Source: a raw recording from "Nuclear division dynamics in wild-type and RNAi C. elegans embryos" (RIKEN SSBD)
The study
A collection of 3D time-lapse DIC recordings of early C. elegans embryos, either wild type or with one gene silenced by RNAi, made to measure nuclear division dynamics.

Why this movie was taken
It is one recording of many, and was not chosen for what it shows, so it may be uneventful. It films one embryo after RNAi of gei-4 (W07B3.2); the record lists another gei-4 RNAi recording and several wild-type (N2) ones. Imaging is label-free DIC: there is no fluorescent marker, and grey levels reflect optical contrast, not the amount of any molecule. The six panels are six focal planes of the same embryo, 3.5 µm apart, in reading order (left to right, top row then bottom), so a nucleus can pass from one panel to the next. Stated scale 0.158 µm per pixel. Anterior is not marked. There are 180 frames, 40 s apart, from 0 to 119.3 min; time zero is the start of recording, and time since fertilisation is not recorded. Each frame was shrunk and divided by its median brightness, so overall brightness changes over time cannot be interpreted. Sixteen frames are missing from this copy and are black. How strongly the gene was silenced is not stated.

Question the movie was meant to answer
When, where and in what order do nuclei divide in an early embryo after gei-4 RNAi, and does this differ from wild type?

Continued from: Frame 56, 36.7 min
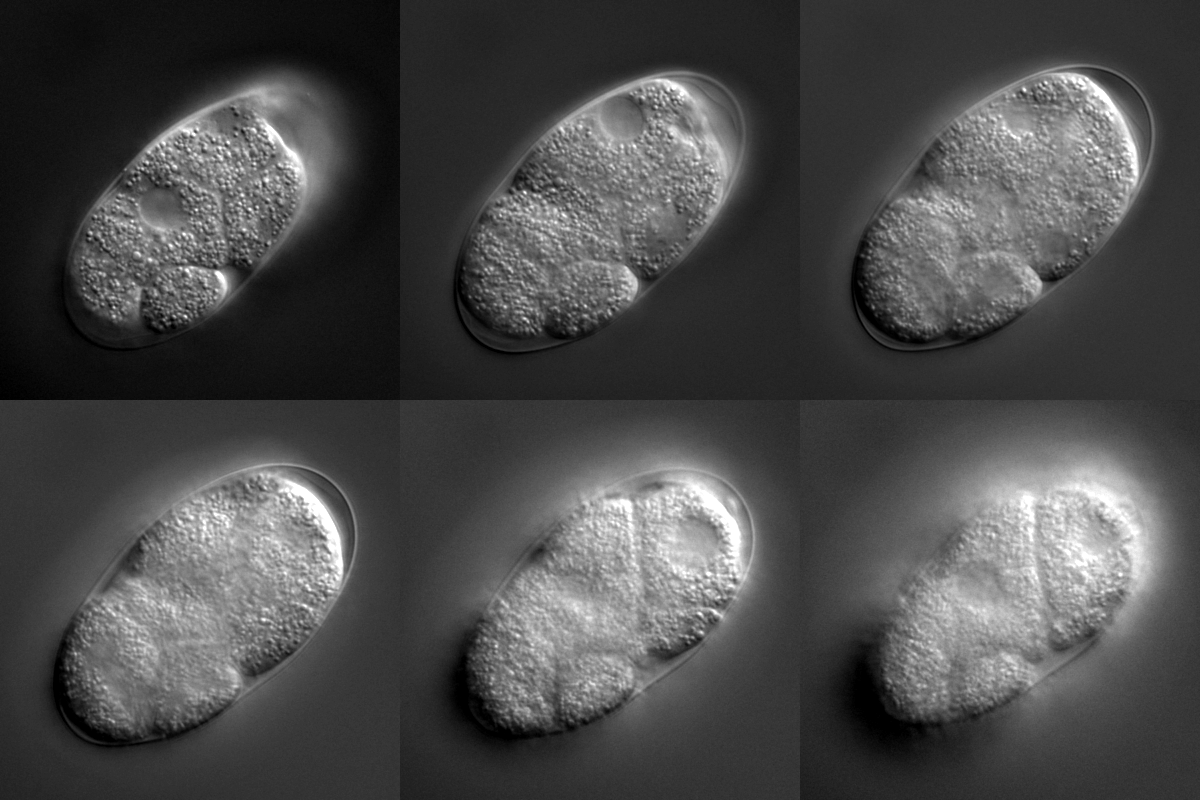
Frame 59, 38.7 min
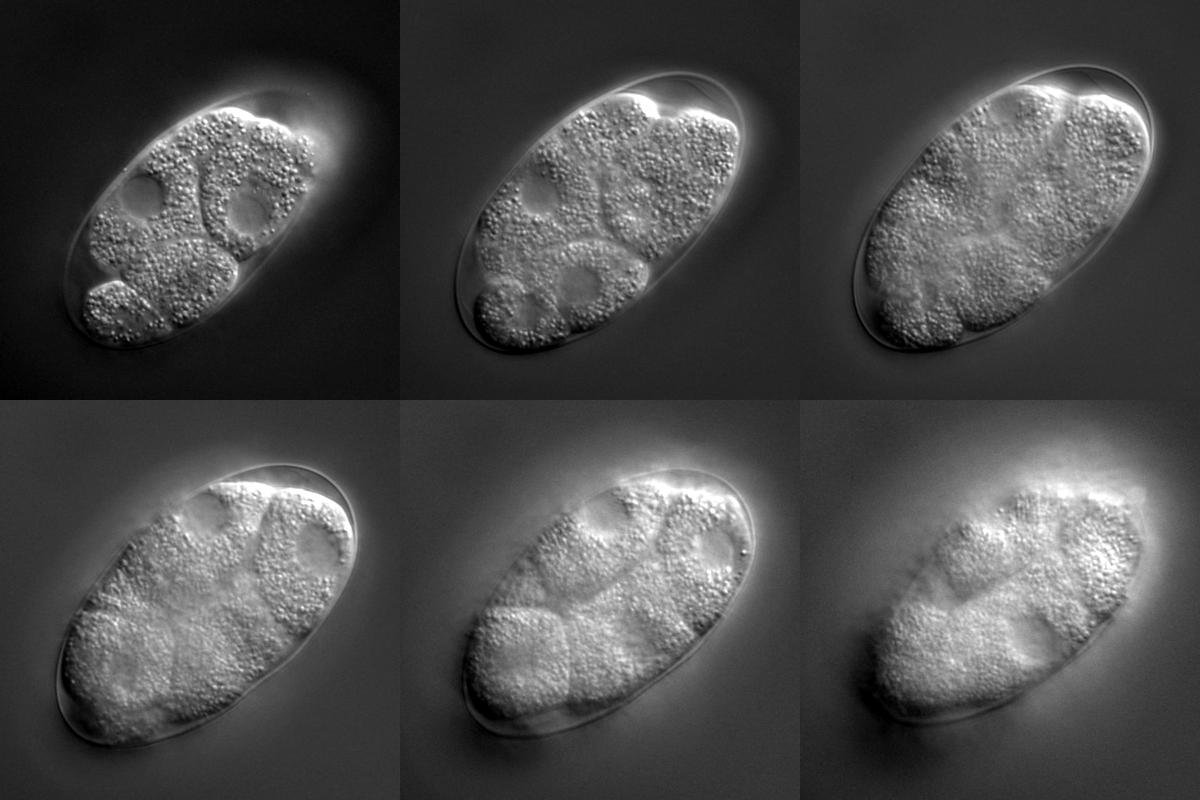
P2 divides, bringing the embryo to eight cells with the lineage order still like wild type. A notch cuts P2's posterior surface by 37.3 min and deepens by 38.0 min. By 38.7 min a small rounded cell, probably P3, touches E, while larger C occupies the posterior end in deeper planes. Clear areas in both suggest nuclei are reforming. P3's size and position fit the asymmetric division that normally segregates germline fate, though fate is not visible.

The cells also roll together around the long axis, mostly after 38.0 min. MS's nucleus rises about one or two planes and E's about one, while ABar's sinks to the fourth and fifth; ABpr's shifts dorsally and ABpl's ventrally. This consistent movement suggests rotation inside the shell rather than migration of individual cells, probably driven by cell rearrangement and mounting compression. Shallow and deep therefore no longer mean simply right and left.

MS and E now have sharp, enlarged nuclei, confirming their return to interphase.

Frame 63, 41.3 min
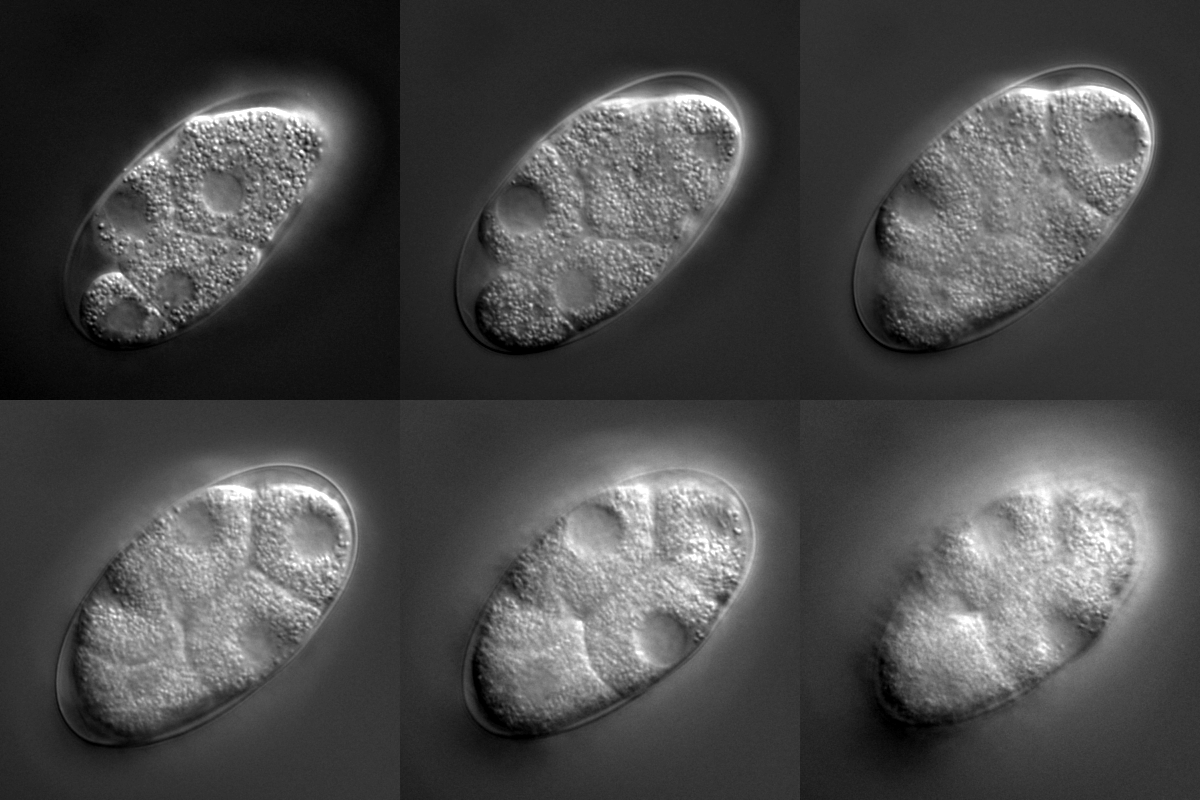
The eight cells stay in interphase while the embryo rolls further around its long axis and packs together. MS's nucleus shifts sideways mostly before 40.0 min, then slows. E, ABal and ABpl nuclei each rise by up to about one plane as those of ABpr and ABar sink. The ventral MS, E and P3 now lie shallow, ABal and ABpl on one flank, ABar and ABpr on the other: roughly a ventral view. In other mounted embryos, left–right division broadens the body, and compression commonly turns it this way, so the roll need not be a gei-4 effect. The flanks fit wild-type handedness if planes run away from the viewer.

E has lost its rounded bulge into MS; their contact straightens and the ventral notch narrows, probably as adhesion recovers after cytokinesis. P3's nucleus is now distinct, supporting P2's completed division, while C's remains faint. The four AB nuclei are large and intact; in wild type, these cells divide next.

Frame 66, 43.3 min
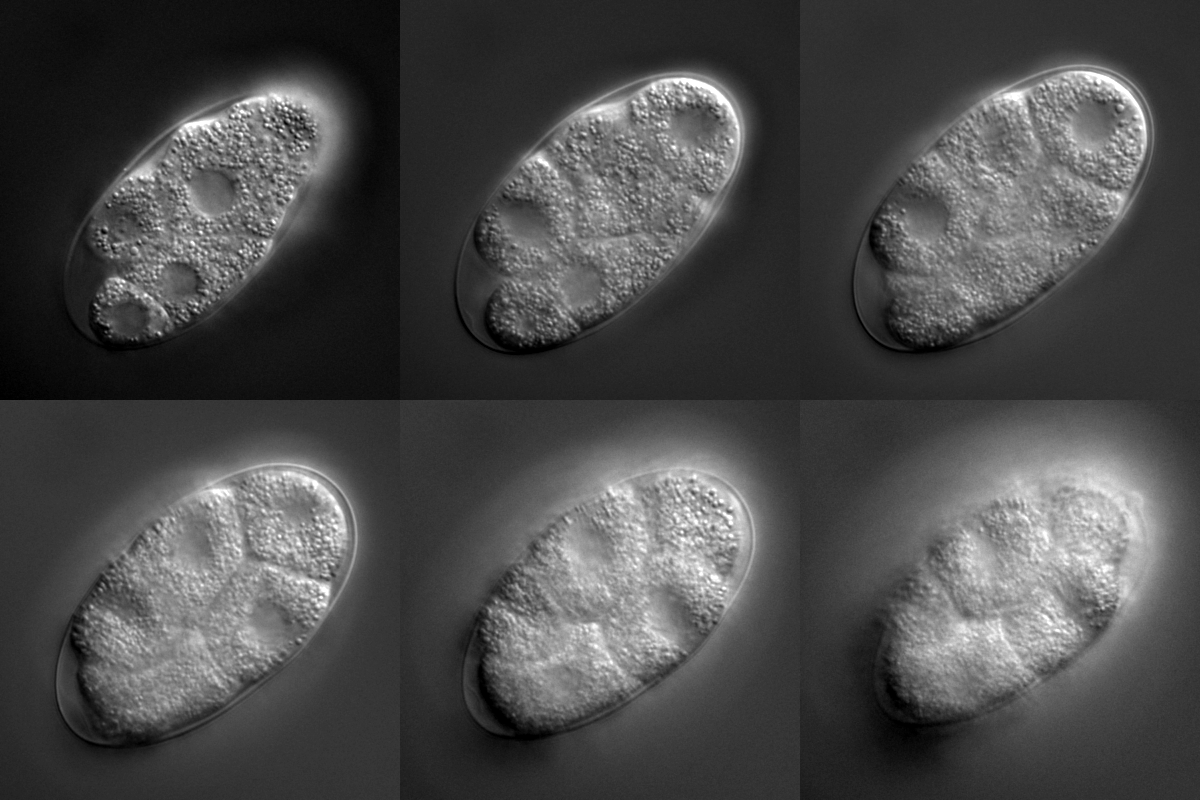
The four AB granddaughters are probably entering mitosis together, ahead of the rest of the embryo. ABar's nucleus was sharply outlined at 42.0 min but had softened by 42.7 min and is now a broad, diffuse clear area. ABpr's becomes elongated and irregular over the same period, while ABal's and ABpl's edges blur. Envelope breakdown is therefore likely under way, clearest in ABar, although refocusing caused by the roll could soften some edges, and no spindle or furrow is visible.

The cells also change shape, mostly between 42.0 and 42.7 min: ABal rounds and pushes into the anterior gap, and a deeper cleft separates ABpr from the posterior cells. Mitotic cortical stiffening probably contributes. The roll continues, with ABal and ABpl nuclei rising by up to one plane as ABpr's sinks.

MS, E and P3 keep distinct interphase nuclei; C's remains hard to see. This AB synchrony and lead still match wild type.

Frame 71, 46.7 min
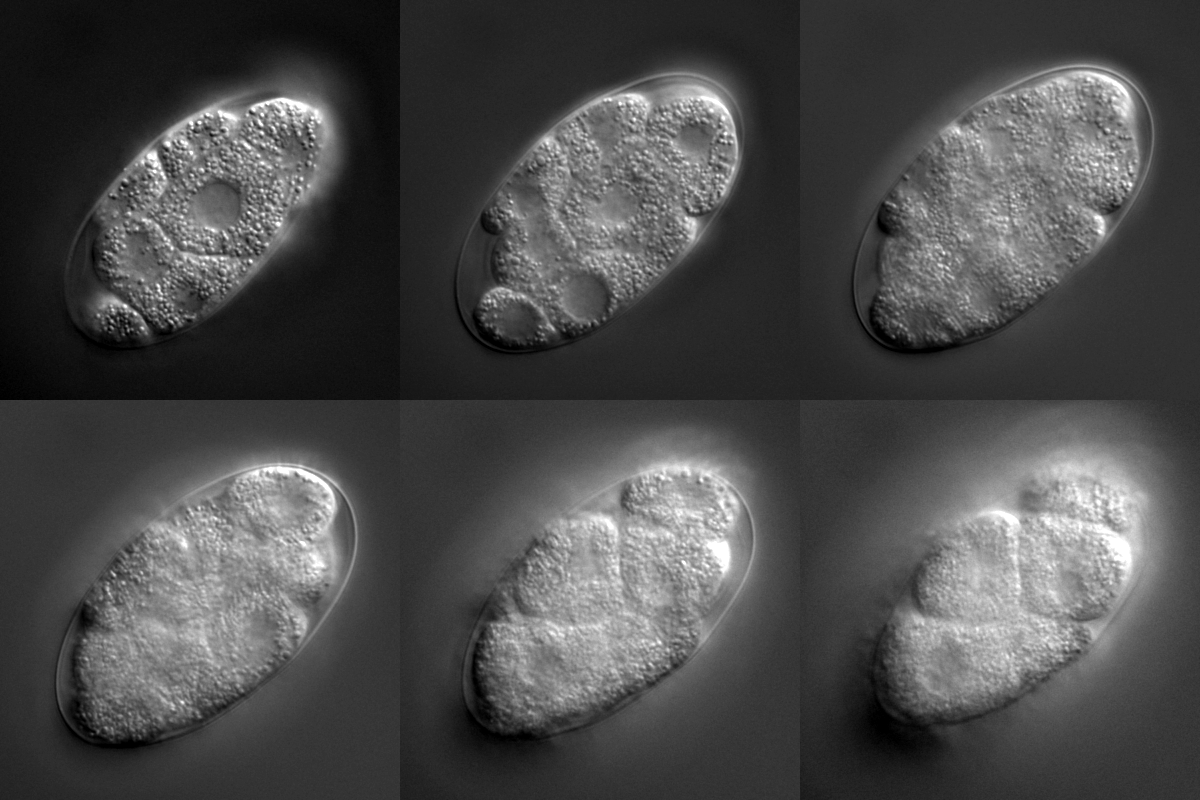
The AB lineage has gone through its third synchronous division, taking the embryo toward 12 cells: probably eight AB descendants plus MS, E, C and P3. ABal and ABpl kept compact clear areas at 44.0 min, so their envelope breakdown may have trailed ABar's. These areas became smaller or less distinct by 44.7 min, as the deeper AB cells rounded. By 46.7 min new clefts cut both the anterior region and ABpl's flank, and sharp new boundaries divide the deep cells. Anaphase and furrowing fell largely in the unseen two minutes, so spindle axes and completion in every cell cannot be established. Soft clear patches in several daughters suggest nuclei are reforming.

MS, E and P3 remain in interphase with distinct nuclei, so the AB lead still matches wild type. Their nuclei lie up to about one plane deeper, probably because AB daughters crowd them or the embryo shifts. This is not evidence of gastrulation, which in wild type begins later, with E's daughters.

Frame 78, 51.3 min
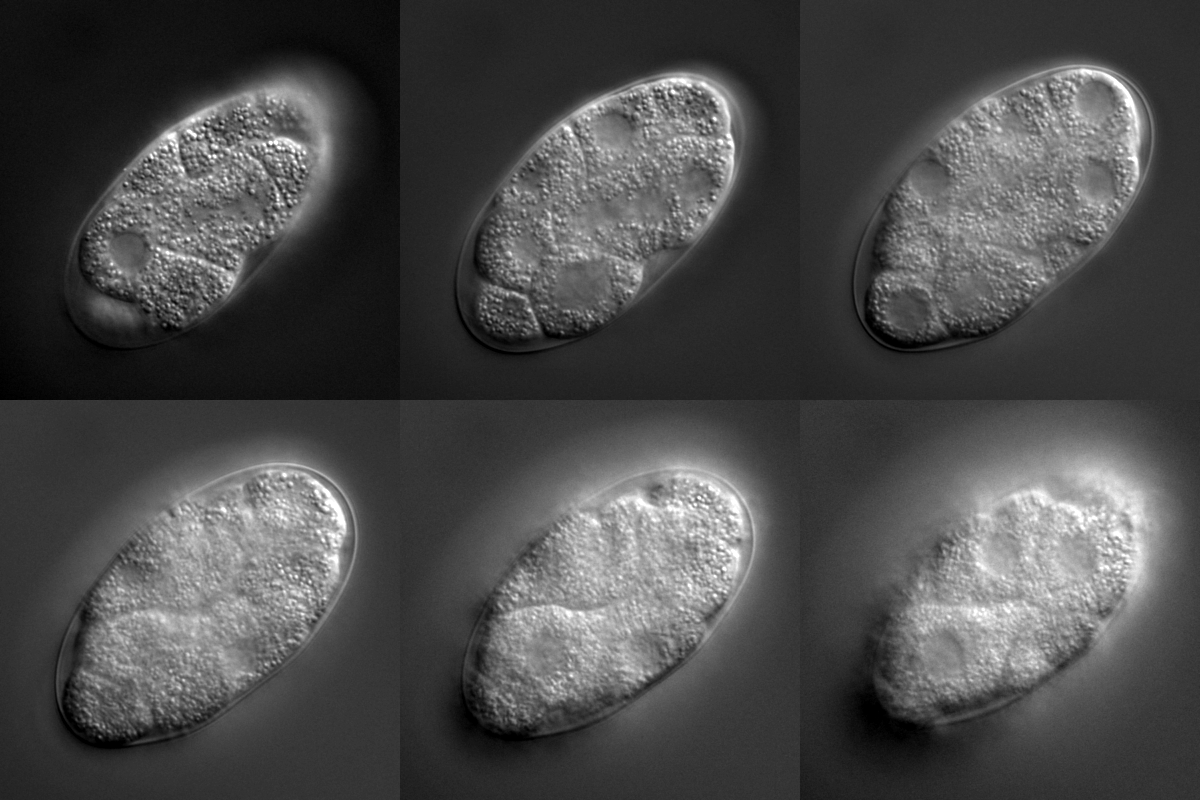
MS is probably in mitosis and E is close behind, while the AB descendants have returned to interphase. MS's nucleus was sharp at 48.0 min, softened by 49.3–50.0 min, and by 51.3 min is an unbounded clear area stretched roughly along the embryo's long axis. Its envelope has probably broken down and a spindle may be forming, though no furrow is visible. E's nucleus enlarged, then its edge blurred at 50.7–51.3 min. E also rounds abruptly after 50.7 min, opening a ventral notch against MS that probably reflects mitotic cortical stiffening.

Several smooth, bounded nuclei now lie in the AB daughters at different depths, supporting the third AB division. These cells flatten together, erasing the lobes and clefts along the flank and much of the anterior gap, probably as adhesion recovers after cytokinesis.

C and P3 keep intact nuclei, P3's about one plane deeper, probably through crowding. MS just before E, with C and P3 later, follows the wild-type order so far.

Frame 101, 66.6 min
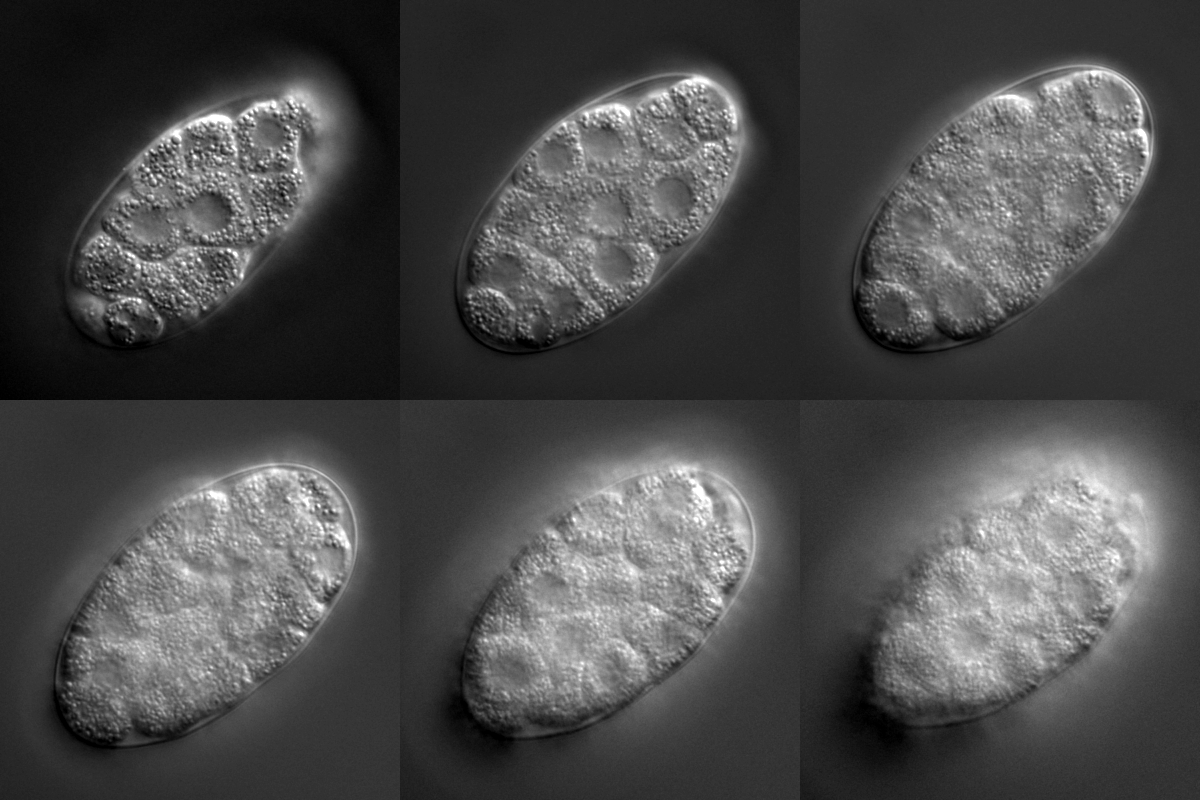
The embryo has finished another round in each lineage and is now probably at about 24 cells, mostly in interphase. MS and E led, about a minute apart: a cleft crosses MS by 52.7 min while E carries an elongated clear band, and by 54.0 min a boundary separates E into Ea and Ep. Ea's nucleus is already clear at 54.7 min and Ep's by 55.3 min. C followed. Its nucleus was distinct until 54.7 min, gave way to an elongated clear band by 55.3–56.0 min, probably its spindle with asters, and a boundary divides the cell by about 58.0 min.

The AB cells kept sharp nuclei at 58.7 min. Several had rounded, with stretched or diffuse clear areas, by 61.3 min, and smaller lobed cells with new boundaries filled the embryo by 64.0 min. This is probably their fourth division, about 17–18 min after the third. P3 probably divided at about the same time, since a small rounded cell appears by 64.0 min at the posterior tip beside another with its own nucleus. These would be P4 and D, but I cannot yet say which is which.

Nuclei are smaller because cleavage adds no volume. E's daughters still reach the surface, so gastrulation is not visible. The order still fits wild type.

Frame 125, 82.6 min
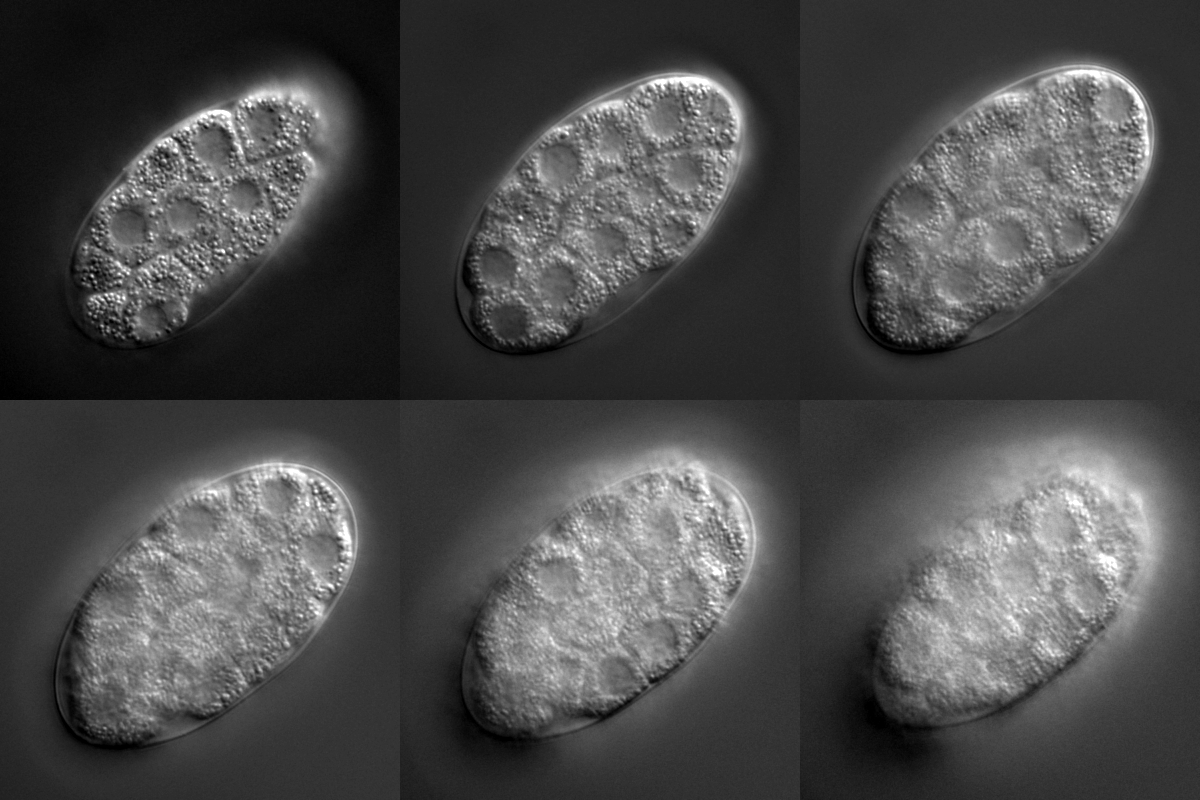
The MS branch has divided again while the AB cells remain in a long interphase, and C's daughters follow, so the embryo probably has about 26–28 cells. Two ventral nuclei, probably MSa and MSp, were sharp at 69.3 min and lost their outlines at about 71.3–72.0 min, one slightly ahead of the other, indicating envelope breakdown. Stretched clear bands at 72.7 min and a cleft at 73.3 min show anaphase and furrowing. Smaller nuclei reform in the daughters by about 74–75 min. This is about 21 min after MS itself entered mitosis.

Two nuclei in the deep posterior cells, probably C's daughters, are distinct at 78.0 min but fade from their neighbouring planes together by about 81 min. Mitotic entry therefore explains this better than displacement. The anterior and flanking AB nuclei stay mostly large and sharp, consistent with lengthening cell cycles before their fifth division.

Ea's nucleus, followed from E's division, stays in the second plane until about 80 min and then begins to sink; by 82.6 min it is about as clear in the third plane, beneath shallower cells, while a gap widens under the posterior flank. This is probably the start of its ingression. In wild type, Ea and Ep are the first cells to move inside, at the 26-cell stage (PMC4152275), through apical actomyosin constriction, although the membrane and myosin are not seen here. No timing defect is evident.

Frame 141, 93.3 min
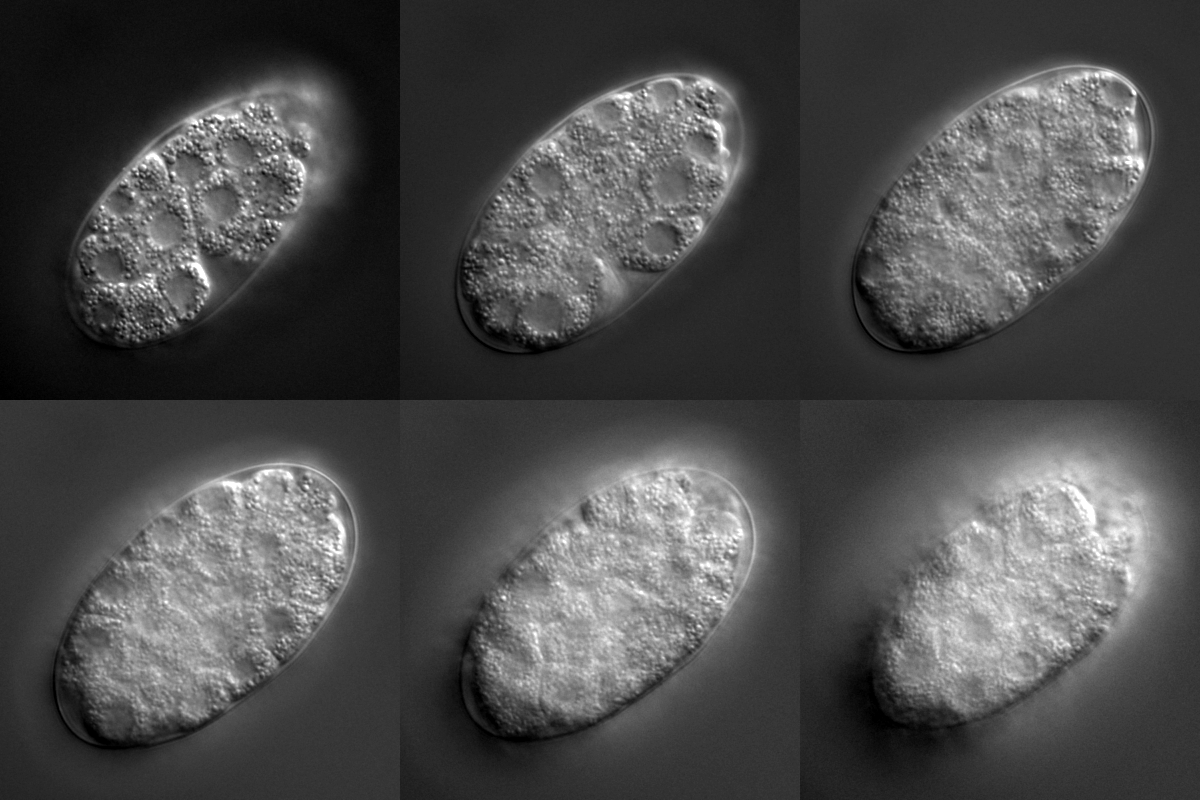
The AB lineage has probably gone through its fifth division, while Ea and Ep lie inside the embryo in interphase and then enter mitosis. The large AB nuclei start to fade or deform around 86.0 min as cells lengthen and lobe. By 90.0–93.3 min, smaller nuclei lie in more numerous superficial cells. This is roughly 25 min after the fourth round, so the AB cycle is still lengthening, as in wild type; individual spindles and an exact cell count are not resolved.

Ea's nucleus settles in the third plane and Ep's joins it by 86–88 min, side by side beneath shallower cells. Both can be followed back to E's division, which strengthens the reading of ingression. Ea's outline is lost at about 91.3 min and Ep's at about 92.7 min, without becoming sharper in deeper planes, so envelope breakdown is likelier than further sinking. Their cycle has lasted about 40 min, and they trail the MSa and MSp mitoses by about 20 min. Wild type shows about 42 and 19 min, a lengthening set by high WEE-1.1 in E (PMC4152275).

The two cells born from P3, probably P4 and D, keep large nuclei. Beside them, a ventral–flank cleft deepens, probably reflecting cell rounding and gastrulation rearrangements. No clear gei-4 defect appears.

